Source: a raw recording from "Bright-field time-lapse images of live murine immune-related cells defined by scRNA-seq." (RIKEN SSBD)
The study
The depositors filmed single live mouse cells in bright field, then isolated each with an automated cell picker and profiled it by single-cell RNA sequencing, which gave its type. One set covers three cell lines (T cell, leukemia, hematopoietic progenitor); the other covers primary blood CD4+ T, CD8+ T and B cells.

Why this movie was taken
It is one of many recordings made to pair label-free images with a sequencing-defined type. This cell was assigned to the T cell line; the three lines were apparently imaged as a mixture (inferred from the file name). Greyscale transmitted light, Nikon Ti2-E, 20x objective, one focal plane, no reporter; brightness is optical contrast and depends on focus. 30 frames, 1 min apart, 0 to 29 min. The field is 32 x 32 µm, enlarged 4x from 100 x 100 pixels (0.08 µm per pixel as shown), so fine detail is limited. Contrast is fixed; no frames were dropped or averaged. The crop appears re-centred on the cell, so travel cannot be measured. No treatment or control is recorded; medium, temperature and substrate are unknown. It was not chosen for any event.

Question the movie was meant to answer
What do the outline, size and internal texture of this cell look like in bright field, and do they change over 29 minutes?

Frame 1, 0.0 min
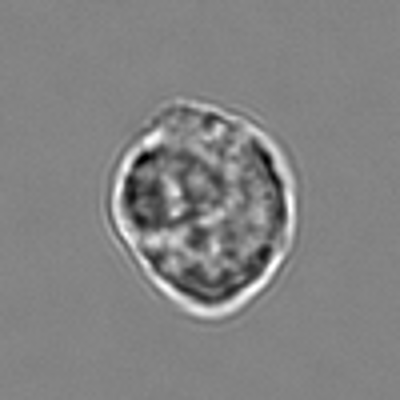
This is a single live mouse cell that sequencing later assigned to a T cell line. Such a cell is mostly nucleus, wrapped in cytoplasm holding mitochondria, vesicles and other organelles, all under a thin actomyosin cortex. Cortical tension rounds the cell. Where the cortex weakens or detaches, pressure can push out a bleb, and where actin polymerises against the membrane, a lamella spreads. Lymphoid cells in general switch readily between these states, so the movie asks whether outline, size and texture hold steady over 29 minutes without any recorded stimulus.

The cell now measures about 14 by 17 µm, roughly twice the diameter of a typical resting mouse T cell, which fits a growing, cycling line. It looks intact, with a continuous, strongly refracting border around most of its edge, but it is not a simple sphere. One end tapers bluntly, while at the opposite end the bright rim breaks off and a paler, thinner cap extends beyond it, probably a broad bleb or lamella. A rounded, dark-bordered compartment about 6–8 µm across lies against one side and may be the nucleus, its inner bright patches perhaps nucleoli or chromatin; without a DNA marker, an overlying fold or a large vacuole remains possible. The surrounding granular cytoplasm suggests many organelles. I see no cleavage furrow.

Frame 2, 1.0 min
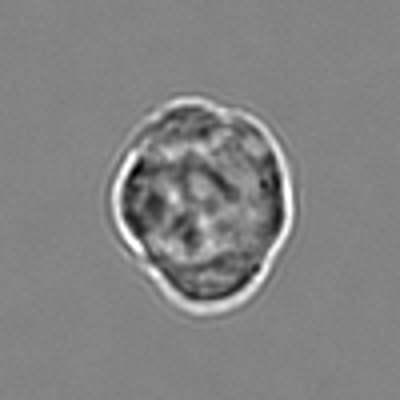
The cell is remodelling its cortex within a minute while keeping its overall size, still about 14 by 17 µm, so material is probably being redistributed rather than volume gained or lost. The pale cap has become a distinct rounded lobe: a refractile border now runs around its tip, and a small notch separates it from the neighbouring shoulder. That favours a thick, cytoplasm-filled bulge over a flat lamella. It could be a bleb rebuilding its actin cortex, but actin-driven protrusion would also fit. At the opposite end, the blunt taper has broadened into a lobe with shallow indentations on both flanks, perhaps where actomyosin tension is locally higher.

The interior has rearranged just as quickly. The lower border of the supposed nucleus has broken into separate dark patches, although part of its upper border persists. This weakens the nuclear reading, because a nucleus should keep its boundary; moving folds or organelles, cell rotation or a focus shift could all explain the change.

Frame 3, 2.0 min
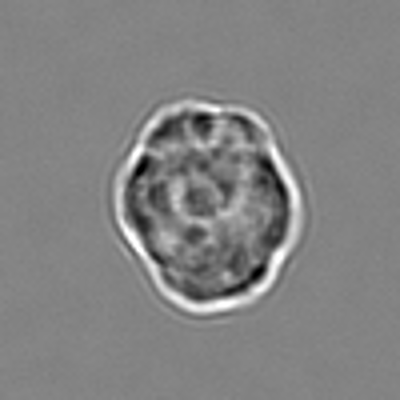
The cell keeps redistributing its cortex rather than growing: it still measures about 14 by 17 µm. The rounded lobe has lost its separateness as the notch beside it flattened, and the neighbouring shoulder now forms part of one broader cap. A new indentation on that shoulder roughly faces one on the opposite flank, so the cap meets the cell body at a shallow neck. Local actomyosin contraction there, or a bulge whose base stays tethered while its front widens, would fit. The blunt lobe at the other end has also widened. Neither neck lies near the middle or cuts deeply, so neither suggests cytokinesis.

Inside, the long dark fold is gone, and a dark body about 2–3 µm across with a bright surround sits centrally, where a bright patch was. That reversal could be a shift in depth or focus, so the body could be a nucleolus or a vacuole. A smaller dark body below it roughly kept its place, so not everything was rearranged.

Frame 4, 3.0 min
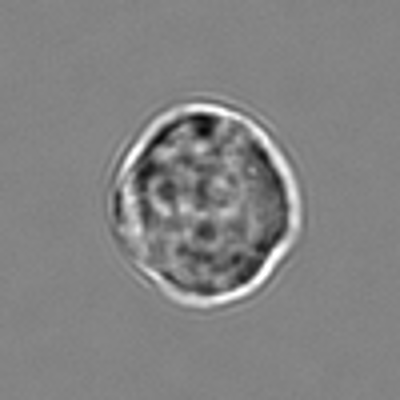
The cell has rounded up while starting a new surface change on one flank. Its length fell slightly to about 16 µm and its width rose to about 15 µm, and the cap has merged smoothly into the body as its neck disappeared. A bulge reabsorbed by renewed cortical tension would do this. The shallow indentation on one side of the opposite lobe persists, so relaxation is uneven.

On the flank below the former neck, the strong border has broken over about 7 µm, leaving a pale strip beside an inner bright line. It resembles the cap at the start, and could be a shallow bleb whose membrane has lifted off the cortex, or a thin lamella. The outer edge has barely advanced, so a tilted or out-of-focus edge is also possible.

Inside, the large central dark body has lost its outline, weakening the idea of a stable nucleolus or vacuole there. The smaller body below it remains, as does a dark body under the former cap.

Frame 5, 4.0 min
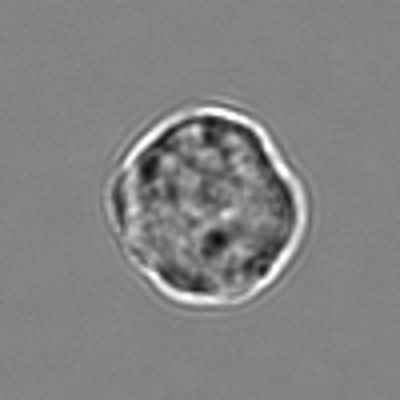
The cell is pushing out a small local bulge while the rest of its cortex relaxes and re-tightens. On the flank where the border had broken, the outer membrane now stands nearly 2 µm from the inner bright line, up from just over 1 µm. A thin continuous edge encloses a dark, fairly uniform strip, with a notch at one end of its base. This favours a real protrusion over the tilted edge I allowed for earlier. A shallow bleb fits best, with the inner line perhaps marking the old cortex or the organelle-rich cytoplasm, though a lamella seen side-on remains possible.

On the opposite flank, the persistent indentation has nearly smoothed out, while another has formed about 7 µm along the border, where the cap's neck dented the cell two minutes ago. That stretch had straightened in between, so the cortex probably stayed tenser there and has pulled in again. The bulge kept its place, so whole-cell rotation is unlikely.

Inside, the lower dark body is darker, about 1 µm displaced and now has a smaller companion, suggesting mobile vesicles or droplets, though focus contributes. The ringed bodies nearer the centre have faded.

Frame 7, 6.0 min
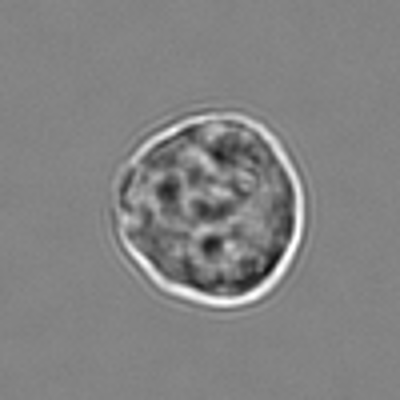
The cell is taking its small bulge back in and tightening into a rounder shape. Most of the retraction came in the first minute: the dark strip between the outer membrane and the inner line shortened from about 5 to 3 µm, and by now it is also thinner, about 1 µm. The strong border then closed in from one end. A shallow bleb regaining its actin cortex and being pulled in by myosin would do this within a minute or two; a retracting lamella is still possible. The opposite flank lost its indentation, passed through a brief angular corner and is now smooth. The cell measures about 15 by 16 µm, but a thinner rim suggests some focus change, so I would not infer volume loss.

Inside, the lower dark body faded and re-darkened almost in place, which suggests one persistent structure moving through focus. A second body darkened where a faint one already lay, so its prominence is no evidence of transport.

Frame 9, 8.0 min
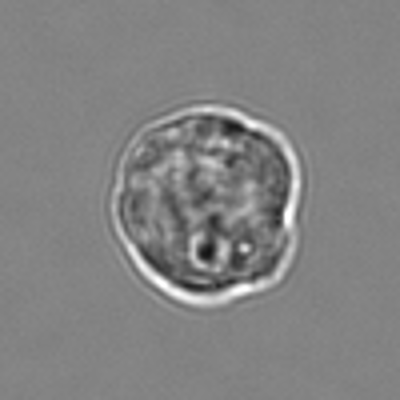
The cell has finished taking in its small bulge and is now deforming the opposite flank, so cortical activity has moved while overall size has held at about 15 by 16 µm. By 7 min a thin, continuous border had closed over the former bulge, and the opposite flank was already slightly flattened. Within the next minute that flank folded inward at one point and the nearby border dented at another, setting off a lobe about 6 µm across with a paler rim. The lobe's tip lies little beyond the earlier outline, so inward pulling at its two shoulders, probably by actomyosin, explains more of the shape than outward growth. A weakly supported cortex between them could still be starting a bleb.

Inside, the lower dark body again kept roughly its place and gained a sharp, bright surround about 3 µm wide. This strengthens the case for one persistent structure, perhaps a vacuole or lipid droplet, though focus shapes that ring. The other dark bodies nearer the former bulge have faded.

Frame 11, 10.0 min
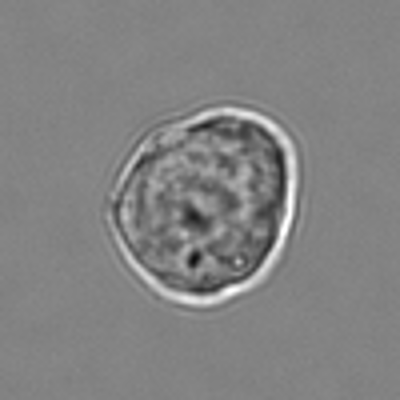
The cell is drawing in two opposite flanks and lengthening obliquely between them. At 9 min a kink dented the border beside the former bulge by about 1 µm, while the cell's adjoining end pushed out by about 0.6 µm. A minute later that flank was flattened and the lobe on the opposite side had been absorbed: one of its shoulders had flattened by 9 min, and a smooth, strong border then ran across the site. The cell now measures about 14 by 16.5 µm, against 15 by 16.4 µm at 8 min. Contraction of facing flanks that squeezes cytoplasm toward the ends would fit, as would a slight tilt of the whole cell. Inward pulling also explains the vanished lobe better than the start of a bleb.

Along the flattened flank a pale strip about 5 µm long lies between the thin outer edge and a dark inner line. The cytoplasm may have drawn back from the membrane there, though a tilted edge is also possible.

Inside, a bright-edged oval with a dark ring appeared centrally, then faded, leaving a dark patch. It could be the nucleus around a nucleolus, but a passing fold is as likely. The lower dark body lost its bright surround yet, like a small granule beside it, roughly kept its place. Both are probably real organelles or inclusions, but the lost ring looks like a focus effect and no longer supports a vacuole or droplet.

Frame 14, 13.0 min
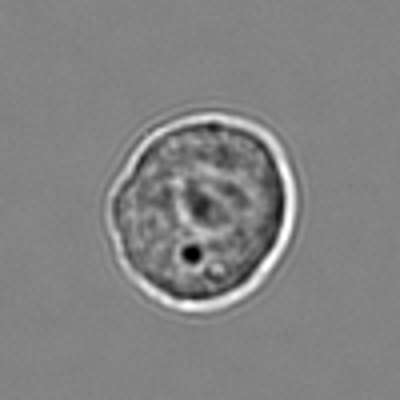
The cell reached its narrowest shape and then let its drawn-in flanks relax. At 11 min it measured about 13.7 by 16.5 µm, and a nearly straight, faint border ran along the flank beside the former bulge. A minute later that border moved out by 0.5-1 µm with a thin edge, and by 13 min a strong, smooth border enclosed it. The opposite flank also eased outward, leaving a cell of about 14.5 by 16 µm. The refilled flank did not pass its earlier position, so relaxation of a contracted stretch explains it better than a fresh bleb, although brief detachment of membrane from cortex remains possible. Projected area dipped by about 8% between 8 and 11 min and mostly recovered, which could reflect a thicker or tilted cell rather than lost volume. A small notch remains beside a low lobe at the flank's lower end.

The lower dark body became round and very dark, about 1.5 µm across, and its bright surround returned with little displacement, so I was too quick to set aside a droplet or vacuole. The ringed granule beside it, if the same one, wandered over 1 µm per minute and drew closer, suggesting a mobile vesicle. The central dark patch persisted and now lies with a second inside a pale-edged oval of about 6 µm, perhaps nucleoli, although that is small for this cell's whole nucleus.

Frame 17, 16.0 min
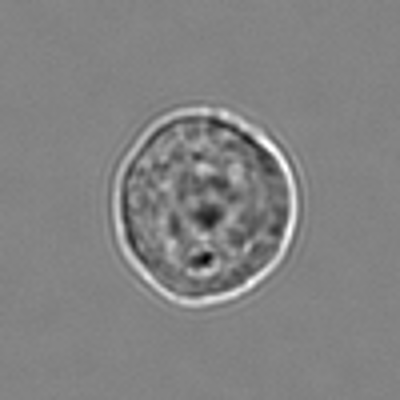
The cell has relaxed its former-bulge flank and passed through a nearly round state before stiffening into a more angular outline. The notch and low lobe were already absorbed at 14 min, and the border was smooth a minute later, as expected if cortical tension evened out. By 16 min the opposite flank had flattened obliquely and another stretch ran nearly straight to a blunt corner, so tension is probably uneven again. Size stays near 15 by 16 µm, with no new bulge.

Inside, the two central patches stay about 3 µm apart while the line joining them turns, most by 16 min, when matching the second is uncertain. Paired nucleoli in a rotating nucleus would fit, but the pale oval around them has broken up, so its edge is weak evidence for an envelope. The lower dark body stayed round until 15 min, then became elongated within its bright surround, perhaps two apposed vesicles or a focus change. The mobile granule stayed about 2 µm away until 15 min, then was lost from view; I cannot infer fusion.

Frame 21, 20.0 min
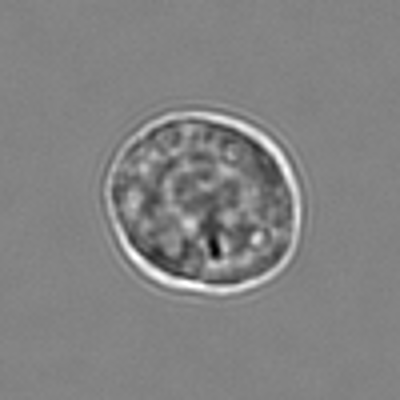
The cell is shifting cortical tension around its edge, turning its long axis without growing. The outline sharpened into several blunt corners by 18 min, as if stiff and slack stretches of actomyosin alternated. Beside the lower dark body, a pale sector about 5 µm long then lay between a dark inner line and the outer border. The dark line was gone a minute later, but from 17 to 20 min the border along and beside this sector moved out by about half a micrometre and became one end of a smooth oval, about 14 by 16 µm, which replaced the corners. A slack or briefly detached stretch that bulges shallowly and is then refilled by cytoplasm fits this better than a passing fold, while the stretch under the dark body flattened inward. Focus may still contribute to the pale sector, and slight rotation to the turn of the axis.

The lower dark body went from oblong to round and very dark at 19 min, then to a rod about 2 µm long, turned steeply from its earlier axis. A tumbling elongated inclusion or two apposed vesicles now fits better than a spherical droplet.

The pale-edged compartment, roughly 6 µm across, showed at 17 min, faded and returned, so it may be real and drifting through focus. The persistent dark patch now lies outside it, weakening my paired-nucleoli reading.

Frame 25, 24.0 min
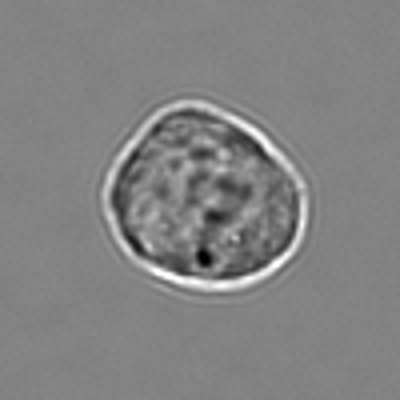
The cell has rounded up again and then lost that symmetry, as expected if cortical tension evens out and becomes patchy. A brief corner at 21 min, with a thin, faint border over bright patches, was gone a minute later when the outline was nearly round. By 23 min one flank had straightened, and by 24 min two nearly straight flanks met at a blunt apex opposite the lower dark body. Taut actomyosin along the straight stretches, with cytoplasm filling the slacker apex, would fit. Size is about 15 by 16 µm, with no distinct bleb.

The lower dark body shortened, broke into a patchy ring around a paler centre, then became round and very dark, about 1.5 µm across. A tumbling rod seen end-on or clustered vesicles remain possible, and focus contributes. A ringed bright granule moved about 2 µm inward, mostly between 21 and 23 min, suggesting a mobile vesicle or droplet. The 6 µm compartment lost its outline again, so it still cannot be identified as the nucleus.

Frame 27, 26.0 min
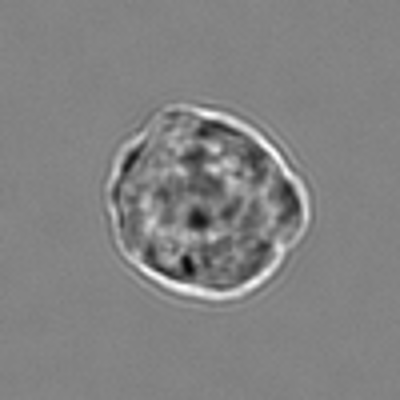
The cell is now buckling its cortex at several places at once. By 25 min both nearly straight flanks had dented inward, leaving the blunt apex as a low cap between two shoulders. A minute later one dent lost its strong border and the shoulder beside it showed a dark crescent about 3 µm long between outer membrane and inner line, like the earlier shallow bleb. Across the cell, a sharp notch cut off a lobe about 6 µm long. Size stays near 15 by 16 µm, so local actomyosin contraction with cytoplasm pushed into slacker stretches fits best, though the thinner rim suggests some focus change.

The lower dark body became a rod about 2 µm long again, supporting a tumbling inclusion over a sphere. It and the persistent central patch both shifted about 1.5 µm the same way relative to the outline, and the bright granule moved with them until 25 min before being lost from view. Shared movement suggests internal flow or slight rotation rather than separate vesicle transport.

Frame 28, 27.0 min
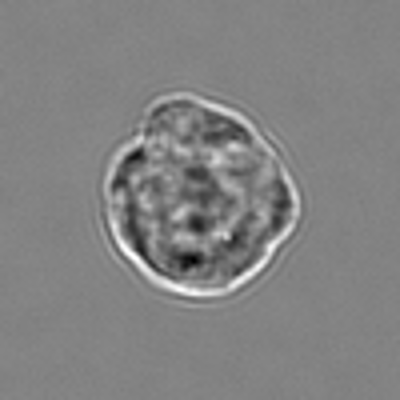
The cell has set its blunt apex off as a distinct lobe at the stretch where the strong border had faded a minute earlier. The lobe's crest has moved out by only about 0.5-1 µm relative to the rest of the outline, while the neighbouring shoulder sank by about half a micrometre, so the sharp notch between them owes as much to inward pulling as to outward growth. A continuous, refractile edge has returned over most of the lobe. Contraction at the base, with internal pressure bulging a weakened cortex that then rebuilds, would fit. The lobe is filled with granular cytoplasm, so it is not a clear bleb that has just lifted off; actin-driven protrusion or a focus change remains possible.

Across the cell, the notched lobe is being reabsorbed as its notch becomes shallower, which suggests contraction is relaxing there. The cell measures about 16.5 µm along the new lobe, and its projected area is unchanged, so redistribution explains this better than growth.

The persistent central patch barely moved, so the lobe did not drag the whole interior with it. The lower dark body changed from a rod to an irregular patch about 2 µm across, which fits clustered vesicles as well as a tumbling inclusion. A bright granule, probably the one lost a minute ago, is back within 1 µm of its last position, so it had more likely left focus than dispersed.

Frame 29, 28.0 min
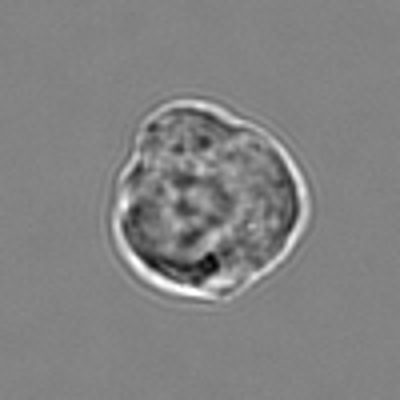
The cell is tightening the base of its new lobe on one side while relaxing other stretches of cortex. The sharp notch has opened into a shallow angle as the neighbouring shoulder drew inward, and a new indentation lies across the lobe's base, leaving a broad cap about 8 µm wide. A strong, refractile edge now surrounds this cap. A bulge rebuilding its cortex as contraction shifts around its base fits well, and across the cell the former notched lobe is smoothed away. Size stays near 15 by 16 µm.

Dark granules under 1 µm across now show within the cap, so organelles may have entered it, although focus could have revealed them. At the opposite pole, the lower dark body has become blocky and joins a dark band several micrometres long beside the border. Next to it the rim is thin over a bright patch, perhaps a small bleb or fold. That body and the central patches appear to shift in opposite directions, weakening my shared-flow reading but leaving rotation or focus possible.

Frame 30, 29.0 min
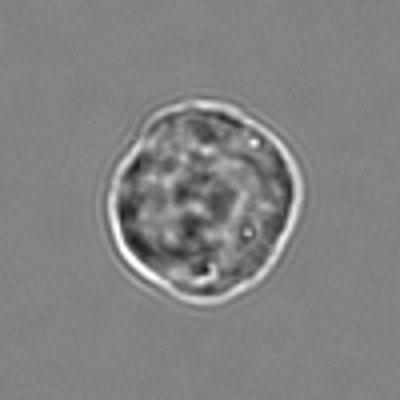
The cell is relaxing the base of its cap, and the cap is merging into a rounder body, still about 15 by 16 µm. The indentation across its base has nearly gone, and only a shallow angle remains on the other shoulder. At the opposite pole, the stretch with the thin rim has become a low bulge about 6 µm wide, with a continuous refractile edge between two slight dents. Its tip barely advanced, so inward pulling at its flanks could explain it as well as a small bleb rebuilding its cortex.

The lower dark body shrank to about 1 µm beside a hooked bright edge, and its dark band broke up. Two bright granules sharpened; one lies near an earlier faint spot, so focus probably contributes. A new dark arc 2–3 µm inside the border could be part of a nuclear envelope, or a fold.

Over 29 minutes, this cell kept its size roughly constant while repeatedly reshaping its outline; its changing texture mixes organelle movement with focus. I saw no division.

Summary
This cell, assigned to a T cell line, behaves as a pressurised body whose shape depends on a restless cortex. Actomyosin tension probably rounds it, drawing some stretches inward while slack ones bulge, stiffen and are reabsorbed. The cell began as a blunt oval with a thin cap (0 min) that became a lobe (1 min) and merged into the body (3 min). One flank pushed out a narrow bulge (4 min) and took it in by about 7–8 min. The opposite flank dented at 8 min; both flanks then drew in, and the cell lengthened to about 13.7 by 16.5 µm at 11 min before refilling by 13 min. It was nearly round at 15 and 22 min, angular at 18 and 24 min, and multiply dented by 25–26 min. A granular lobe was set off at 27 min and was merging by 29 min. Most deformations lasted a few minutes. Classic blebs expand in 10–30 s and retract in 1–2 min (muscle stem cells and models, PMC4632591), so only the narrow bulge fits that cycle, and loosely; frames a minute apart would miss the expansion. No actin or myosin was imaged. Inside, a dark body persisted from early on while other structures came and went.

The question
The movie answers this partly. Outline and size are clear: the cell is a rounded, slightly irregular oval, about 14 by 17 µm at 0 min and near 15 by 16 µm for most of the movie, narrowing to about 14 µm at 10–12 min. Its outline changes repeatedly (0, 4, 8, 11, 18, 24, 27 and 29 min), but its projected area stays at 176–192 µm² with no trend. Texture is answered less well. The interior is granular, with dark patches and a few bright granules, and its pattern changes within a minute. A single plane cannot separate organelle movement from focus or rotation, and I could not identify the nucleus securely. Three other cells of this line filmed the same way are similar in size (mean areas about 170–210 µm²) and reshape at least as much from minute to minute, so this restlessness is not peculiar to one cell. Four cells cannot define what is typical.

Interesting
1. The bulges may recur at preferred sites. Caps opposite the dark body's pole appeared at 0–2 and 25–29 min at nearly the same place, and the opposite end was lobed at 0–2 min and again at 29 min. The dark body stayed on the same side of the cell from 3 to 29 min, which argues against a large in-plane rotation. The narrow bulge at 3–6 min did not clearly recur: the nearby flank that flattened at 10–11 min only refilled. Weak cortex or stable polarity could explain the repeated caps. Confidence is low to moderate, since rolling about another axis is not excluded. Imaging F-actin, myosin and the centrosome in 3D, with and without myosin inhibition, would test it.

2. The dark body moved from about 5 µm inside the nearest border (4 min) to about 4.5 (13 min) and 2–3 µm (24–29 min), while changing from round to rod-like or patchy. The approach was uneven, with a partial return at 20 min. It may be a vesicle cluster or inclusion carried outward. Confidence is moderate that it persists, low on directed movement. Lysosome and lipid dyes with z-stacks would help.

3. Bulges and dents often coincided without visible net growth (for example 26–27 min), suggesting cytoplasm is redistributed at near-constant volume. The exception is the drawn-in shape at 11 min, when projected area dipped by about 8% and recovered within one to two minutes; the cell may then have thickened or tilted. Confidence is moderate for projected size, low for volume. Volumetric imaging of a cytoplasmic dye would test it.

